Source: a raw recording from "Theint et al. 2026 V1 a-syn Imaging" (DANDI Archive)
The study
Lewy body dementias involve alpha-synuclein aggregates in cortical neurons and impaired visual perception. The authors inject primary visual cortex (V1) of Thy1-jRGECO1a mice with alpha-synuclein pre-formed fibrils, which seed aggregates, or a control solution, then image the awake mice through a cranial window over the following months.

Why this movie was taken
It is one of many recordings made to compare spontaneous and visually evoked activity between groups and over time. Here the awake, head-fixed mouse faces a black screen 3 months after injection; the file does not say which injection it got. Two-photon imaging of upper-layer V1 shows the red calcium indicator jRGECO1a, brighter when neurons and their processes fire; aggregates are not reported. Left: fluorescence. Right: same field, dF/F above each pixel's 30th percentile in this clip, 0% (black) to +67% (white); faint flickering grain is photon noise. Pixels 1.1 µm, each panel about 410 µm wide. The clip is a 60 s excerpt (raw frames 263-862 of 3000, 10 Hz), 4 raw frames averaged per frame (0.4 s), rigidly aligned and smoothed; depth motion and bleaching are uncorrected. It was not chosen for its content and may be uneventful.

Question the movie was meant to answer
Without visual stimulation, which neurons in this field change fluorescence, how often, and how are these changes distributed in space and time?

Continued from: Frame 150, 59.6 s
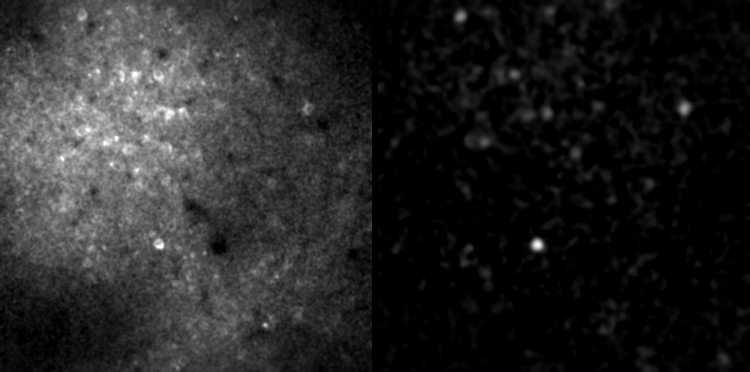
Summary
Upper-layer V1 neurons, probably mostly layer 2/3 pyramidal cells, fired sparsely and in rotation while the mouse faced a black screen. Spiking admits calcium, which jRGECO1a reports as soma-sized rises; before 45 s more than 90% lasted one or two 0.4 s frames. One soma jumped to the top of the dF/F range at 0.4 s and was near baseline by 1.6 s; others climbed in steps, as continued spiking would produce. Losses within one frame fit the sensor, which loses half its signal in under 0.2 s in these mice [PMC6181368].

Loosely shared episodes raised about ten to twenty scattered somata near 3.2-4.0, 7.2-7.6, 12.0, 14.4, 19.6-20.0, 24.0-24.4, 26.4, 32.4-34.0, 45.6-46.4 and 55.2 s. Near silence fell between some of them (9.2, 25.6, 28.0 s). Recurrent or arousal-related input could drive these. Neuropil usually rose too, but hardly at 32.4-34.0 s, and single cells fired strongly when it was almost dark (36.8, 56.0 s). The largest neuropil surge, about 10%, came at 45.6-46.0 s. From 45.2 s the resting structure of the tissue also changed and had not fully recovered by the end, so the plane probably shifted, perhaps because the mouse moved. Many somata then stayed raised until about 50 s.

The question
Mostly answered for the first 45 s, when the tissue kept a constant appearance. Changes occurred in separated somata across the field, usually about five at once and up to about fourteen, with no travelling wave. Of some 190 sites that flashed at any time in the clip, about 70% rose two times or fewer in those 45 s, while a few rose eight times or more. The number active together varied about twice as much as independent firing predicts, so cells were weakly coordinated, but no single frame clearly exceeded chance. Pairs more than about 50 µm apart showed no dependence on distance. The tight group at 26.4 s could be chance.

After 45 s cells entered and left focus, so rates cannot be compared with the earlier part. Spike counts cannot be read, and overall brightness sank by a few percent, as bleaching would give. The clip cannot show an alpha-synuclein effect: the injection is unknown and there is no comparison.

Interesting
1. The neuropil surge at 45.6 s began together with a change in the tissue's appearance. The mouse may have moved, with arousal input and brain displacement arriving at once; axial shifts of several micrometres occur in awake mice [PMC7318612]. Confidence is high that the tissue image changed, moderate that this was depth motion, low that the mouse moved. Test with running and pupil records and a reference volume or a calcium-independent second fluorophore.

2. Somatic firing and neuropil signal partly separated (32.4-34.0, 36.8, 56.0 s). Neuropil may reflect axonal or dendritic input that few local cells convert to spikes; in mouse V1, neuropil is far more coherent between patches than cells are with one another [PMC5519560]. Confidence is moderate that they separate, low on the cause. Test with axon-targeted and soma-targeted indicators.

3. Small puncta stayed bright while nearby cells dimmed, as at the lower edge (13.2, 25.2, 59.6 s). They may be lysosomal jRGECO1a, which has been found with LAMP-1 in mouse V1 [PMC4846379]. Confidence is high that they persist, moderate on identity. Test with LAMP1 staining, plus phospho-synuclein staining to ask whether puncta relate to aggregates, in both injection groups.

